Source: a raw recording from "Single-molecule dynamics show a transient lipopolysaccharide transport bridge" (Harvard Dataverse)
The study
The authors label one subunit at a time (LptA, B, C, D or E) of the machinery that carries LPS from the inner to the outer membrane, and image it in bacteria (inferred to be live Escherichia coli) by TIRF, which lights only the side of each cell next to the coverslip. Fast recordings are for tracking; slower ones, like this, are for how long spots last.

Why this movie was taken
It is one of a set of spot-lifetime recordings. Grey is fluorescently labelled LptC, the inner-membrane-anchored subunit (tag and dye unknown). Cells are untreated, with no recorded stimulus; outlines are not shown. Single panel, 30.7 µm wide, 0.080 µm per pixel; 150 frames, 0.50 s apart, 0 to 74.8 s, the start of a 200 s recording. It is a spot-rich crop, smoothed, background-subtracted, with fixed contrast and no bleach or drift correction. Spots are diffraction-limited; they can vanish by bleaching, blinking or leaving the lit zone, and some may be dye on the glass.

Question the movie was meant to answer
How long do individual LptC spots remain visible, and do they move or stay in place?

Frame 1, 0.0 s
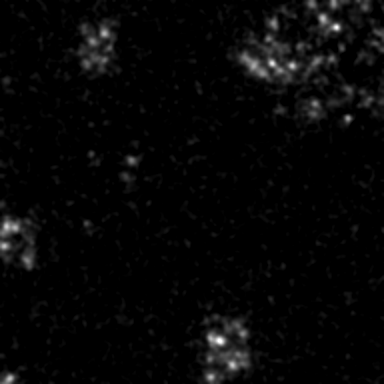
The bacteria, probably E. coli, carry LptC in the inner membrane, where it helps move LPS outward. In work on this pathway, LptB hydrolyses ATP to power LptF and LptG, which extract LPS from the inner membrane. LptC, anchored by a single transmembrane helix, receives it on its periplasmic domain and passes it to LptA, and joined LptA domains bridge the periplasm to LptD/E in the outer membrane. An LptC locked into a complete bridge should be held nearly still by the outer membrane, whereas LptC outside a bridge should diffuse in the fluid inner membrane. Spot lifetime and mobility therefore probe how long bridges last, although bleaching also limits lifetime.

At the start, the labelled LptC is confined to cell-sized or larger patches: a few isolated ones, about 3 to 5 µm across and perhaps holding more than one cell, and a crowded group. Within them, distinct bright spots sit on a dimmer, uneven haze, so LptC is scattered over the imaged membrane rather than gathered at one site. The haze probably combines moving, out-of-focus and unresolved molecules, and the brightest spots may hold several LptC copies. The few lone spots between patches could be dye on the glass. One frame cannot yet show which molecules are anchored.

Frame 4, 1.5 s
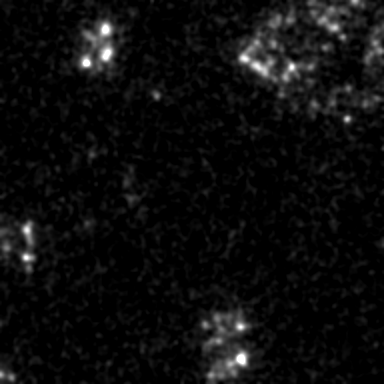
LptC now appears to be in at least two states, some of it held in place and some mobile. One spot at the lower edge of the upper isolated patch, and another in the patch at the edge of the field, stay put within about a spot's width from 0.5 s; two more inside the crowded group keep their places from the first frame. Another inner-membrane protein of E. coli, TatA, diffuses at about 0.13 µm²/s (PMC4276291), enough to wander about half a micrometre between frames, so these LptC molecules are probably held, perhaps in bridges, although chance overlap in crowded patches can mimic this.

Other LptC spots are brief or newly arrived. The brightest in the lower patch sinks into haze by 1.0 s, while another, farther down, sharpens, and two bright spots appear in the upper patch by 1.5 s. Diffusing LptC that stops would sharpen this way, but blinking or overlap could too, and the empty background also brightens after the first frame, so part of the rise may be imaging.

The lone spot just below the crowded group also never moves, so stillness alone cannot prove a bridge: it could be dye on glass. In 1.5 s, lifetimes have only a lower limit.

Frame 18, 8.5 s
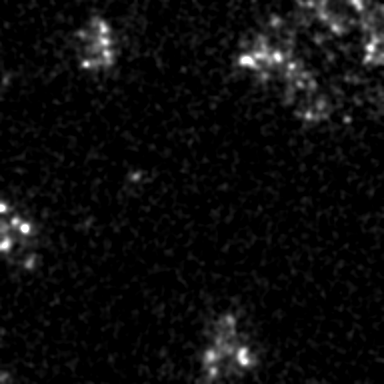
Most LptC is still redistributing on a timescale of seconds, while a few sites hold it for much longer. Two spots inside the crowded group, one of them in its upper part, keep the same positions from 1.5 to 8.5 s. The spot at the lower edge of the upper patch also remains. These are the best candidates so far for LptC held in bridges, although repeated occupancy, or dye beneath a cell, could mimic one long stay.

Elsewhere LptC moves or gives way. The brightest signal in the upper patch shifts about 1 µm along it between 2.0 and 6.0 s, sometimes splitting, so it probably holds several mobile copies. The left-edge patch loses its discrete spots to haze by 5.0 s, then shows spots in a new arrangement. The spot in the lower patch dims at 2.5 s, is bright from 4.0 to 5.5 s and is gone at 6.0 s, so it did not simply "stay". Blinking fits, as does another LptC visiting nearby.

Between patches, faint signal flickers within about 3.5 µm, perhaps a cell with little labelled LptC. The lone spot below the group persists, so dye on glass remains possible.

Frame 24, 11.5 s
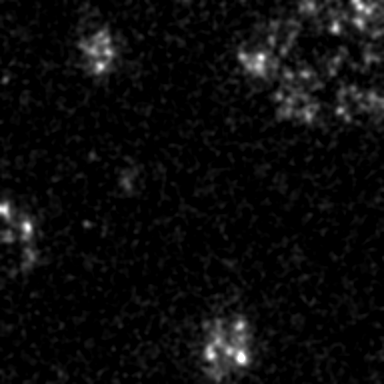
LptC keeps reshuffling from frame to frame, but two long-held spots now disappear. The spot at the lower edge of the upper patch, in place since 0.5 s, stays within about a spot's width and brightens around 10.0 s, but is missing at 11.5 s, when other LptC is bright about 1.2 µm away. Inside the crowded group, a spot seen there from the start holds its place until 10.5 s and is lost by 11.5 s, while the one in the group's upper part remains. LptC release from a bridge after some 10 s, followed by diffusion, would look like this, but so would bleaching or blinking. Their separate fates argue against a change in focus or light.

Elsewhere, LptC reappears at the same place. A spot at the crowded group's lower edge vanishes at 9.5 s and returns by 10.0 s. In the left-edge patch, another weakens around 9.5 to 10.0 s, then recovers by 11.0 s. Blinking of a held LptC, or fresh LptC visiting one site, probably explains this.

The lone spot flickers but neither moves nor steadily fades, so dye on glass is not excluded.

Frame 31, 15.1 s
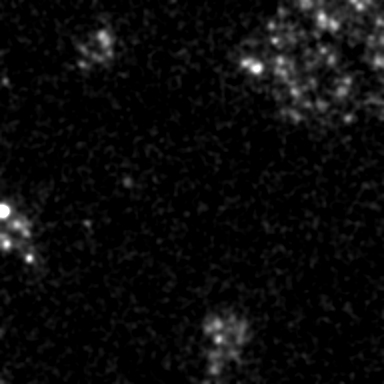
LptC now shows stops of about 1 to 3 s, while much of the rest keeps redistributing. In the upper patch, signal near the top brightens at 12.6 s, stays within about 0.5 µm through 14.6 s and fades by 15.1 s; newly stopped LptC, or a small cluster that still jostles, fits. Another spot in the left-edge patch stays mostly within about 0.3 µm from 12.0 to 15.1 s. At the tip of the crowded group, a bright spot seen by 14.1 s persists, splitting for one frame and ending within about 0.1 µm of where it began. Capture into bridges would explain such pauses, but chance overlap or several LptC together could account for the brightness.

The spot at the field edge disappears at 13.1 s and returns brighter at the same site by 14.1 s, so blinking or reoccupation still limits lifetime readings.

These stops are short beside the site in the crowded group's upper part, occupied in every frame since the start. That one could be LptC in a very stable bridge or dye beneath a cell; the unmoving lone spot below the group keeps the second reading possible.

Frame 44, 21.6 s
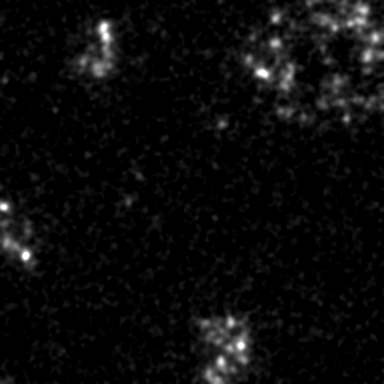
LptC keeps switching between brief stops and movement, with only a few positions occupied throughout. LptC at the lower end of the left-edge patch wanders only about 0.3 µm while brightening by 20.6 s, and that patch's site at the field edge stays filled for all 6.5 s. Bridge-held LptC could do this, with a second copy arriving to explain the brightening.

Shorter stops are commoner. In the crowded group, one spot is in place from 17.6 to 19.6 s but lost by 20.6 s; release, bleaching or blinking would each fit. At the top of the upper patch, LptC is bright at 18.1 s, dim at 20.6 s and bright again at 21.6 s, so that site is probably refilled or blinking.

The tip of the crowded group now looks less like one captured LptC: its signal dims at 17.1 s, smears, and peaks up to about 1 µm apart between frames, suggesting several mobile or exchanging molecules.

A dim lone spot in an otherwise empty area, unmoving since the start, goes dark in a single step at 15.6 s, as one bleaching dye would. It had already outlasted most LptC stops here, and the brighter lone spot below the crowded group still persists, so bleaching alone probably does not end most 1 to 3 s stops.

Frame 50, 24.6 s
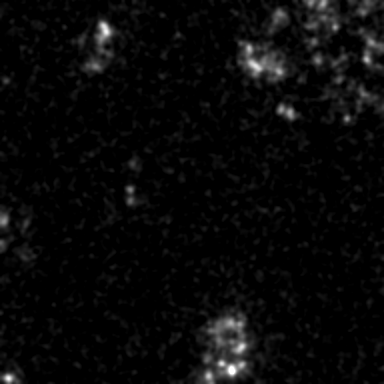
LptC now separates into long-occupied sites and sites that empty within seconds. Deep in the crowded group, one site stays occupied throughout, brightest at 22.1 to 22.6 s; a spot at the group's lower margin also holds its place. Both could be bridge-held LptC, although replacement at one site would look alike.

At the left-edge patch, LptC loses its bright lower spot after 22.1 s, reshuffles, and fades to haze by 24.6 s. The lower patch stays bright, so uniform bleaching is unlikely; local bleaching, blinking or release fits.

At the group's tip, LptC peaks about 0.9 µm away by 22.1 s, then mostly keeps that new place despite a diffuse frame at 23.6 s, suggesting repeated occupancy or several molecules.

Between patches, one LptC spot stays from 23.1 to 24.1 s and has a neighbour by 24.6 s. Overlap is less likely in this sparse area, but dye on glass remains possible.

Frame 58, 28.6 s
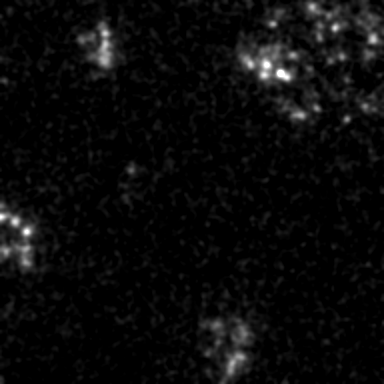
LptC refills a patch that had just emptied, so local loss of spots here is mostly reversible. The left-edge patch goes from haze at 24.6 s to several sharp spots by 25.1 s. Bleaching alone cannot explain this; LptC returning or stopping, blinking, or a change in cell contact with the lit zone could. One spot there then holds place from 26.6 to 28.1 s. Meanwhile the lower patch loses its sharp spots to haze by 28.1 s.

In the brightest patch of the crowded group, LptC at two neighbouring sites keeps its place within about 0.3 µm from 26.1 to 28.6 s, as bridge-held LptC would, while a brighter spot lasts only at 25.1 s.

Between patches, one site is bright at 25.1 s, empty at 26.1 s and occupied again by 26.6 s, favouring blinking or replacement over one uninterrupted stay.

The lone spot moves less than about 0.1 µm throughout, consistent with firmly anchored LptC or dye on glass.

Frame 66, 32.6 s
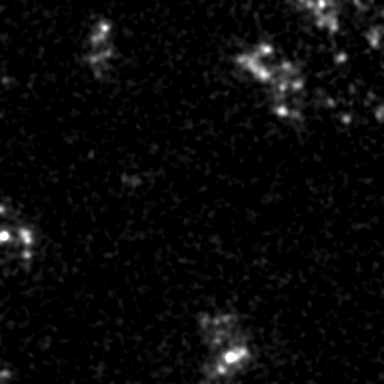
LptC is captured and lost independently in different cells. In the lower patch, a bright spot absent at 29.1 s appears by 30.1 s and creeps only about 0.3 µm by 32.6 s, gaining a neighbour about 1 µm away from 31.6 s. Joining of mobile LptC to a bridge fits this, though its brightness suggests several copies and the slow creep suggests loose tethering or exchange rather than one rigid anchor.

In the crowded group, the two neighbouring spots hold until 29.1 s but are both lost to haze by 30.1 s. Paired loss so quickly could be coincidental release or bleaching, or that cell shifting in the lit zone; general defocus is unlikely because the lower patch sharpens then. At the group's lower margin, LptC signal fades by 32.1 s, then a bright spot appears about 1.4 µm away, suggesting exchange rather than one long stay.

The top site of the upper patch is bright again around 31.1 to 32.1 s, supporting reoccupation or blinking. The lone spot below the group still does not move, so dye on glass remains possible.

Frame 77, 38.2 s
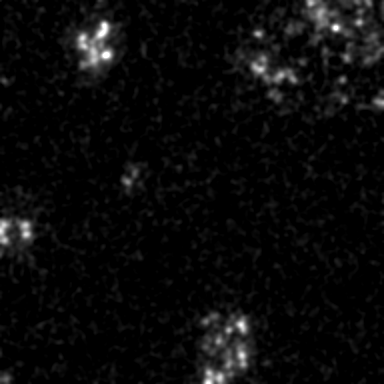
LptC trades one dominant site for many weaker ones in the lower patch. The spot captured around 30.1 s is still visible at 34.6 s, having crept about 0.5 µm along the patch in all, and is lost in the next frame, while its neighbour, about 1.2 µm away, stays bright to 35.1 s. By 36.1 s, several dimmer spots are spread across the patch. Release and redistribution could produce this, as could bleaching combined with unrelated arrivals.

In the left-edge patch, two LptC sites hold within about 0.6 µm until 36.1 s, are both lost at 37.1 s, and nearby spots reappear by 38.2 s. The patch's total signal dips and recovers too, so permanent bleaching is not the cause; changing cell contact with the lit zone, blinking or chance loss of several molecules could be. The upper patch instead gains several bright spots, so signal is not falling everywhere.

The lone spot below the crowded group, nearly constant in place and brightness for 34.6 s, goes dark in one step by 35.1 s. A single dye bleaching fits that best, whether it sat on glass or on firmly held LptC, so immobile dye can survive here far longer than most LptC stops.

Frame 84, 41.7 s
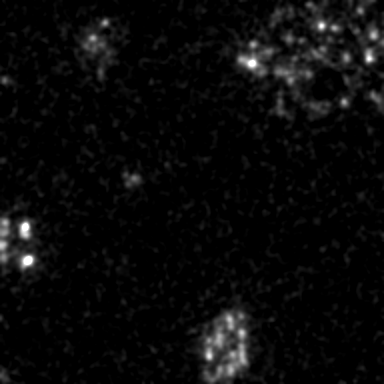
LptC is being held at new sites in some cells while another loses most of its bright spots. At the tip of the crowded group, a smear at 39.2 s sharpens by 40.2 s into a spot that keeps its place within about 0.2 µm to 41.7 s. Mobile LptC joining a bridge would look like this, though earlier exchange here means several copies could contribute. By contrast, a spot at the group's lower margin is bright only at 40.7 s, so transient crowding or blinking is likelier there.

In the left-edge patch, one LptC site is seen repeatedly but dims at 40.2 s, and another appears about 2.6 µm away by 41.2 s and brightens. Meanwhile, the upper patch fades mostly to haze; its top spot holds position but is dim by 41.7 s. Release, bleaching or changed cell contact could explain that loss.

Between patches, LptC stays within about 0.5 µm of one site in every frame but 39.7 s, as it has mostly done since about 35.6 s. With so few neighbours, overlap is unlikely, so this is a cleaner candidate for LptC held for several seconds, though blinking or replacement could be hidden in the gap.

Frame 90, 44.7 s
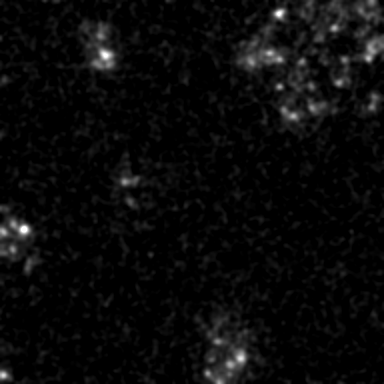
LptC is now newly held at a few places while larger assemblies break up. In the crowded group, a spot appears near the lower margin by 42.2 s and keeps its place within about 0.1 µm to 44.7 s. At least 2.5 s of such stillness fits LptC captured by a bridge, though a series of brief occupants is possible. The tip proves to hold several molecules: its spot elongates at 42.2 s, resolves into two about 1.1 µm apart at 43.2 s, then gives way to dim signal by 44.7 s.

In the left-edge patch, the upper LptC spot stays within about 0.3 µm throughout. The lower one drops sharply at 42.7 s, partly recovers and is a faint smear by 44.7 s, probably by losing copies to bleaching, blinking or release. Meanwhile, the upper patch regains a bright spot from 44.2 s, so its fading was partly reversible.

Between patches, the held LptC keeps its site within about 0.1 µm throughout, while other LptC appears beside it, 1.3 µm or more away, at 42.2 to 44.7 s. Held and moving LptC in what is probably one sparsely labelled cell is what partial bridge occupancy would give.

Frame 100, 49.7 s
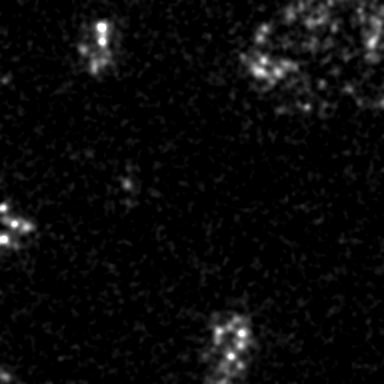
LptC is being held for several seconds at once in separate cells, then lost one site at a time or several together. In the lower patch, one site keeps its place within about 0.2 µm from 46.2 to 49.7 s, while another about 3 µm away holds until 48.7 s and is then lost. Bridge-held LptC with independent release fits this, though bleaching or blinking could also end the second stay.

In the upper patch, a spot near the top persists from 46.2 s and brightens; a second joins it about 1.1 µm away by 48.2 s and stays, suggesting new captures. At the crowded group's lower margin, one bright LptC spot peaks at 48.7 s and nearly disappears by 49.7 s, while a dimmer neighbour stays within 0.1 µm from 47.2 s, so the whole cell did not defocus.

The left-edge patch differs: two held spots blur into haze together at 48.7 s, and sharp signal returns in a new arrangement. The patch's total LptC signal barely changes, so the molecules probably spread out rather than bleached or left the lit zone; near-simultaneous release or a brief local defocus would do this. Between patches, the LptC site held since about 35.6 s empties after 47.2 s.

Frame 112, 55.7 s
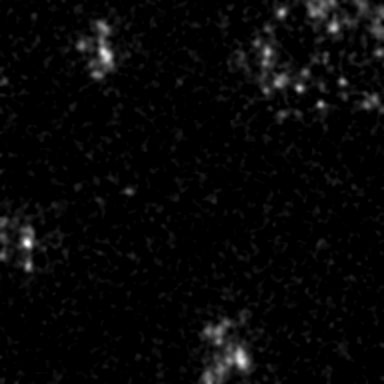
LptC held at several sites is let go or goes dark early here, and new sites fill within seconds. In the lower patch, the spots that had lasted until 49.7 s are lost to haze by 50.7 s. One upper site is bright again at 51.7 s. Then, from 53.2 to 55.7 s, the right-hand cell margin of the patch shows LptC at two peaks up to about 1 µm apart that alternate in brightness, at a place already filled several times before. Capture of mobile LptC by neighbouring bridges fits this, but several copies exchanging in a crowded stretch of membrane fits as well.

In the upper patch, the second spot is gone by 50.7 s, while the top one holds until 51.7 s, then fades. This separate loss suits independent release, bleaching or blinking.

In the crowded group, LptC at two sites stays within about 0.1 µm from 54.7 to 55.7 s, too briefly to prove anchoring.

Between patches, LptC keeps one site within about 0.4 µm from 50.7 to 54.7 s, apart from one empty frame, before disappearing. Overlap is less likely in this sparse area, making it a cleaner candidate for a bridge-held molecule, though replacement or dye on glass remains possible.

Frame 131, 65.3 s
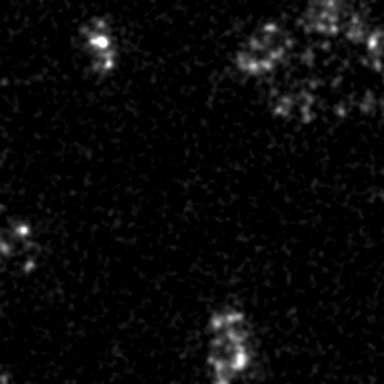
LptC keeps returning to the same few places while the spots between them come and go. In the lower patch, the paired peaks seen from 53.2 s dim and drift a few tenths of a micrometre around 60 s, then both are bright again near their old places by 64.3 to 65.3 s. LptC repeatedly rejoining a bridge-rich stretch would fit, as would blinking or several copies. In the upper patch, one site is occupied in most frames from 57.2 s, and a brighter spot is seen about 1.8 µm away at 65.3 s.

In the crowded group, one of the two sites held at 55.7 s empties after that frame and is refilled by 58.2 s, while the other stays occupied within about 0.1 µm until 58.2 s, a stay of about 4 s. LptC streaks about 2 µm long at the lower margin, each lasting one frame or so, suggest molecules moving along a cell or close neighbours. The site in the group's upper part is still occupied.

Between patches, LptC signal flickers over about 3.5 µm in a narrow line until 62.2 s, then is absent to 65.3 s. This fits mobile LptC in one sparsely labelled cell better than dye on glass.

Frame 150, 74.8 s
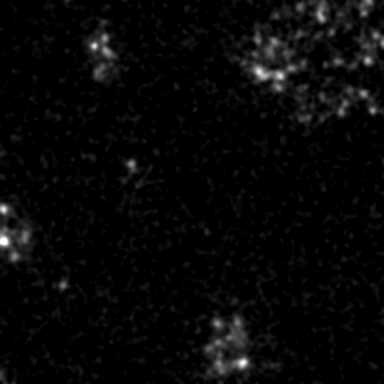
LptC ends the clip still stopping and moving on, with several stays of about 3 to 6 s. In the upper patch, one spot keeps its place within about 0.1 µm from 69.3 to 74.8 s, the stillest new stay here. At the crowded group's tip, a spot appears by 66.8 s and is seen within about 0.3 µm until 73.3 s, with a neighbour about 1.5 µm away by 70.3 s. By 74.8 s the site is dark, with LptC bright about 1.5 µm away. Bridge-held LptC could do this, but its fluctuating brightness suggests several copies or refilling.

In the left-edge patch, one site holds from 66.8 to 70.3 s, then another about 2 µm away from 71.8 s. The lower patch's recurring site is filled from 66.3 to 72.3 s, lost to haze at 73.3 s and refilled within about 0.8 µm by 74.8 s.

The site in the crowded group's upper part, occupied since the start, ends at 66.3 s; a dimmer spot about 0.4 µm away remains. LptC in a very stable bridge, or dye beneath a cell, could last so long.

Between patches, faint LptC signal returns and sharpens at one place by 73.3 s. Below the left-edge patch, a new lone spot holds from 73.3 s; dye on glass is possible.

LptC is thus probably a mixture of mobile and transiently held molecules, although blinking and replacement leave true bridge lifetimes unresolved.

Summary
LptC, working with LptB/F/G in the inner membrane, passes LPS to LptA, which bridges to LptD/E in the outer membrane. In E. coli, outer-membrane proteins and LPS are reported to be immobile, with LptD in clusters (PMC11912417), so LptC in a complete bridge should be nearly still, while LptC outside one should diffuse. In this movie, LptC probably switches between these states: spots hold place for seconds over a changing haze. Most stays last under 2 s; some last 3 to 6 s (46.2 to 49.7 s, lower patch; 66.8 to 73.3 s, crowded group's tip) and a few about 10 s (0 to 10.5 s, crowded group; 0.5 to 11.0 s, upper patch; about 35.6 to 47.2 s, between patches). Two sites are far more persistent: one in the crowded group's upper part is occupied to 66.3 s, and one in the lower patch can be seen in most frames for all 75 s. These could be LptC in very stable bridges or dye beneath cells. Summed over time, the patches resolve into parallel rod-like bands about 0.8 µm apart, probably cells side by side, and their signals rise and fall independently. With no stimulus, this resembles ongoing turnover under a slow loss of signal, by about 30% overall.

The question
Partly answered. Linking spots that stay within about 0.24 µm from frame to frame, and leaving out the most obvious fixed spots, about two thirds of appearances in the patches last one frame, a quarter last 1 to 1.5 s, about 5% last 2 to 3 s and about 1% longer. Stays of 2 s or more number 66, against about 3 when the same frames are put in random order, so chance overlap does not explain most of them. Crowding and dim frames break tracks, so these lifetimes are minimum values. Held spots mostly stay within 0.1 to 0.3 µm, though one in the lower patch crept about 0.5 µm from 30.1 to 34.6 s. Mobile LptC is inferred from haze, one-frame streaks and signal shifting about 1 µm along the upper patch (2.0 to 6.0 s), because 0.5 s sampling blurs fast molecules. Bleaching is probably not what ends most short stays: three unmoving lone spots outside the patches, probably dye on glass, vanish in single steps only at about 15, 35 and 72 s, and the total signal falls slowly. Blinking, replacement and multiple copies still prevent equating spot lifetime with bridge lifetime.

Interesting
First, LptC reappears near the same places: the field-edge end of the left-edge patch is bright at 15.1, 32.6 and 74.8 s, and one stretch of the lower patch is filled repeatedly throughout. This could mark a lasting LptD/E cluster. Confidence is low to moderate, because crowding, blinking and the crop edge can mimic it, and the most constant sites may be dye. Two-colour imaging with LptD, compared with randomised positions, would test it.

Second, several spots in the left-edge patch can blur or vanish together and return within seconds. At 24.6 and 37.1 s the patch's total signal falls too, so changing contact with the lit zone or chance loss of several molecules fits; at 48.7 s the total is unchanged, so LptC seems to spread out instead. Other patches do not dip in step, so focus or light is not the cause. Confidence in any one mechanism is low. A membrane marker imaged simultaneously, or fixed cells, would separate them.

Third, the region between patches shows only sparse LptC within about 3.5 by 1 µm, as expected for one cell with little labelled LptC. There, LptC is held at one site from about 35.6 to 47.2 s while other signal comes and goes beside it, the clearest view of both states together. Confidence is moderate without outlines. Brightfield images and total LptC signal per cell would test it.

